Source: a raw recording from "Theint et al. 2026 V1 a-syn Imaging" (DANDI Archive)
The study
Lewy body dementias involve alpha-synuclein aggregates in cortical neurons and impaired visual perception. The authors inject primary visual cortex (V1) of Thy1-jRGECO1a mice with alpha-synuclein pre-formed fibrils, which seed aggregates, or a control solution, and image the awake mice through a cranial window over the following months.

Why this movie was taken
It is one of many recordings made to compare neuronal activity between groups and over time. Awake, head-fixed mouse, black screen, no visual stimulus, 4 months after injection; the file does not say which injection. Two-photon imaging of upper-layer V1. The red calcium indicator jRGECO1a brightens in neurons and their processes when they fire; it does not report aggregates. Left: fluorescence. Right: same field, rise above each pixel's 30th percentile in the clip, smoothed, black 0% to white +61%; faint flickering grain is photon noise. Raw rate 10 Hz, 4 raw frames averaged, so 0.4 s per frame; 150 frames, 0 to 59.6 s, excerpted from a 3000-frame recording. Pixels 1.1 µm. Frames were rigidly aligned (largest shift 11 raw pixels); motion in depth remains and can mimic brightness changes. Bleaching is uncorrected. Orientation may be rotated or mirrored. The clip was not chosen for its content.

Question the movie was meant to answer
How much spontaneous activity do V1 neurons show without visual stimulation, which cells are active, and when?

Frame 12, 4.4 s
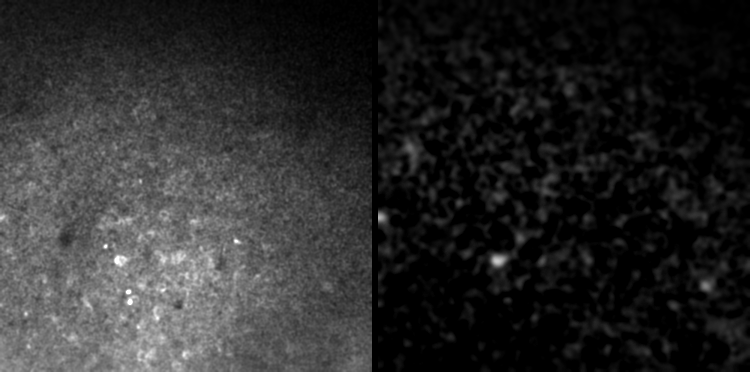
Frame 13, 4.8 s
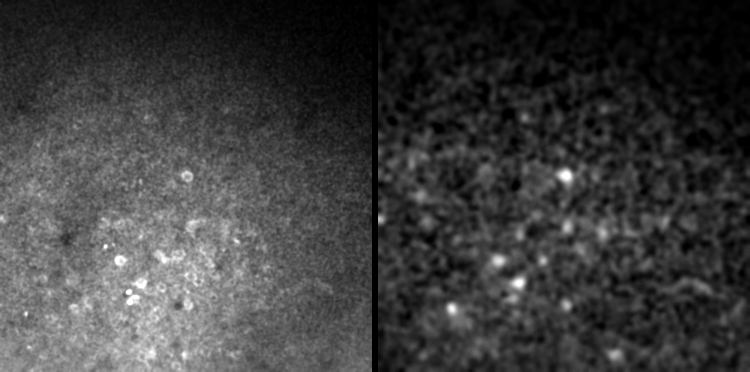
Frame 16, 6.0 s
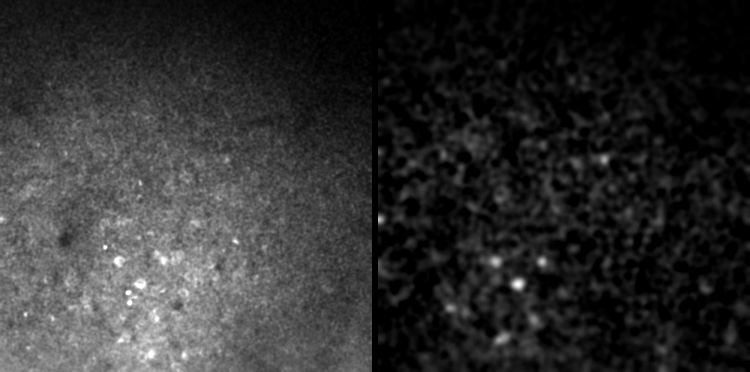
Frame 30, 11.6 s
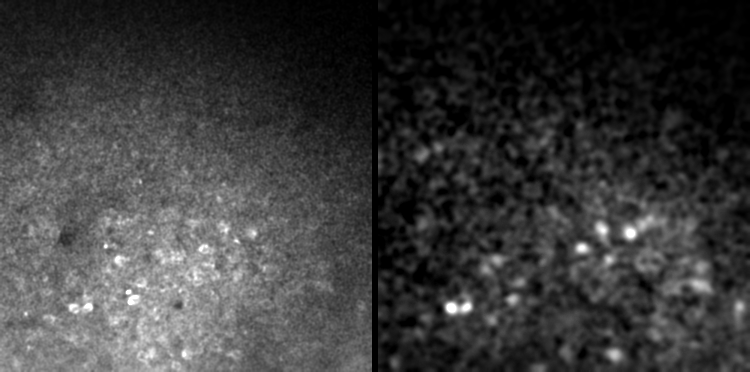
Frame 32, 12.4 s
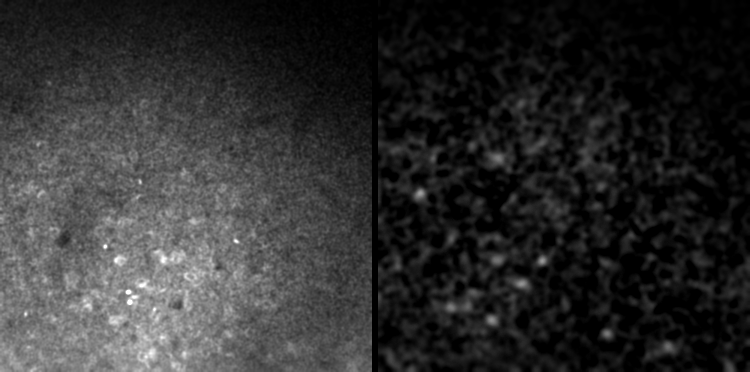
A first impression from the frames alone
Field-wide lulls recur about every 8 s, including one at 16.8 s missing from the notes. Seen: the rise map is almost empty at 16.8 s, as at 40.8, 47.6 and 56.4 s, yet this low is absent from the summary. Combined with the noted lows (about 2.4, 10.8, 24.4, a shallow one near 31, 40.2, 47.6 and 56.8 s), successive intervals are about 6 to 9 s, averaging near 8 s. The broad rises also fall into clusters about 5 to 11 s apart. Known: slow vasomotion near 0.1 Hz and slow arousal fluctuations fall in this range, and haemoglobin can absorb fluorescence. The drop from 56.0 to 56.4 s within one frame looks too fast for a blood-volume change alone. Inference: a slow arousal-linked rhythm of shared input, possibly with a vascular part. Selecting troughs by eye biases toward regularity.

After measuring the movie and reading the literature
Visual cortex falls quiet together, rhythm not shown
In an awake mouse facing a black screen, the imaged patch of visual cortex repeatedly dims for about a second, usually with fewer active cells (no detected activity in 5 of 8 listed lulls), but the proposed eight-second rhythm could not be told apart from irregular fluctuation in one minute of data.

The test that would settle the claim, a spectrum over the full five minutes, could not be run; one minute is available, without pupil, running or vessel measurements. What can be tested shows real quiet moments and no demonstrated pulse.

All eight listed dips lie below the neuropil median, but they differ: four are 9.5 to 12% deep (2.4, 10.8, 24.4, 56.8 s), 40.4 and 47.6 s are 6%, and 31.2 s is 4%. The added dip at 16.8 s is field-wide but lasts one frame at 5%, rank 19. Its black rise map owes much to a display that shows only rises above a percentile. Deeper dips at 4.0 and 14.8 s were not listed.

Cells usually quieten too. Five of eight lulls have no active soma site, but 40.4 s has three and 47.6 s five, against a median of three, so somatic silence is not a rule. In the lowest tenth of frames the mean is 1.0 against 3.3 overall, below every circular shift, and the dips persist when soma surroundings are masked. A gain change is unlikely: none of 10 usable fixed puncta dims as predicted (1.09 real, 0.92 simulated). They brighten slightly, which is unexplained. They are probably lysosomal indicator, known in these mice (inferred). Alignment is steady at the lulls, though image correlation and neuropil are related over the movie (r = -0.52), so a small depth component remains possible.

For rhythm: a raw maximum at 0.133 Hz, and one comb test at p = 0.02, uncorrected. Against it: band p = 0.20, any-peak p = 0.96, and noise through the same detectors gives mean intervals of 7.8 to 9.7 s. It reaches p < 0.05 in 0 of 5 other movies by band or comb test; the nearest, the other 4-month clip of this mouse, gives 0.055 and 0.58. A rhythm holding a tenth of the variance would be found only 28% of the time, so a weak one stays open.

Lulls with fewer active somata occur in six of six clips from four mice, shallower in one; injection is unknown, so no disease link can be drawn. Averaging four raw frames could alias heartbeat or breathing, untested. Coherent V1 neuropil is already published; the source paper itself was unavailable. The cause, arousal or otherwise, is untested. Best reading: ordinary irregular shared fluctuation, read as a cycle.

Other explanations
1. True ~0.13 Hz network or arousal rhythm. For: raw maximum 0.133 Hz, 27% against 15% of variance in band and comb p = 0.02, same-mouse 4-month clip band p = 0.055. Against: band p = 0.20 in main, 0 of 5 replications. Weak rhythm undetectable here. About 13%.
2. Vasomotion or haemoglobin absorption as main cause. For: 0.1 Hz is a vasomotion range (abstracts). Against: 0 of 10 puncta dim as predicted, 7.5% drop in 0.4 s, somata fall too. Vessel diameter not measured; patchy absorption away from puncta not excluded. About 5%.
3. Laser power or detector gain. Against: puncta, and simulated control. The dim upper field dips less (2-4% against 8-10%), which is ambiguous because of dark offset and scatter. About 2%.
4. Motion or focus. Against: no shift or image-correlation loss at the 8 lulls. For: neuropil and image correlation are related over the movie (r = -0.52) and puncta vary in the opposite sense to neuropil, so a small depth component is possible. It likely affects the 42.0 s rise. About 6%.
5. Processing. The 4-frame average and 10 Hz sampling could alias heartbeat or breathing into slow signals; untested, but this should move puncta as well. The percentile-based right panel exaggerates shallow dips such as 16.8 s; the left panel falls too. A 60 s excerpt cannot establish an 8 s period. About 4%.

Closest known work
Nearest opened: PMC5519560 (passages): mouse V1 layer 2/3 neuropil is highly coherent over at least 200 µm, also in quiet wakefulness, attributed to shared input. Same: field-wide neuropil signal in V1. Differs: noise correlations during gratings, OGB and GCaMP6s, no lull timing. Left as new: only the description of lulls in jRGECO1a mice, with no established rhythm.
PMC9950142 (opened): layer 2/3 neuropil calcium follows LFP and Up and Down states; anaesthetised somatosensory cortex.
PMC5648115 (opened): wide-field calcium in awake mice by frequency band, haemoglobin corrected; millimetre scale.
PMC8643497 (opened): fibril-seeded mice, higher pairwise correlation in S1 during whisking, not when stationary.
PMC6181368 (opened): jRGECO1a accumulates in lysosomes in these lines, a likely identity for the puncta.
PMC5105162, PMC8853659, PMC10238096, PMC11023696, PMC12361817 (abstracts only): arousal and vasomotion; leads only.

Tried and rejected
Spectrum, autocorrelation, trough-interval CV at three smoothings, and comb depth, against AR(1) or rank-matched surrogates: in the main movie only the comb favoured rhythm. The first comb had no tolerance around the teeth and was replaced. The reader's eight times themselves have interval CV 0.15, more regular than any automatic detection, as eye selection would give. Other excesses, post hoc and not pursued: pooled peak near 0.35 Hz (3.1 against a 95% maximum of 2.8), any-peak p = 0.022 at 0.35 Hz in other5 and autocorrelation p = 0.018 in other2. My chosen vessel coordinates missed the dark gap. The uneven start of the 56.4 s lull (lower left -9.3%, lower right -4.8%) was not pursued.

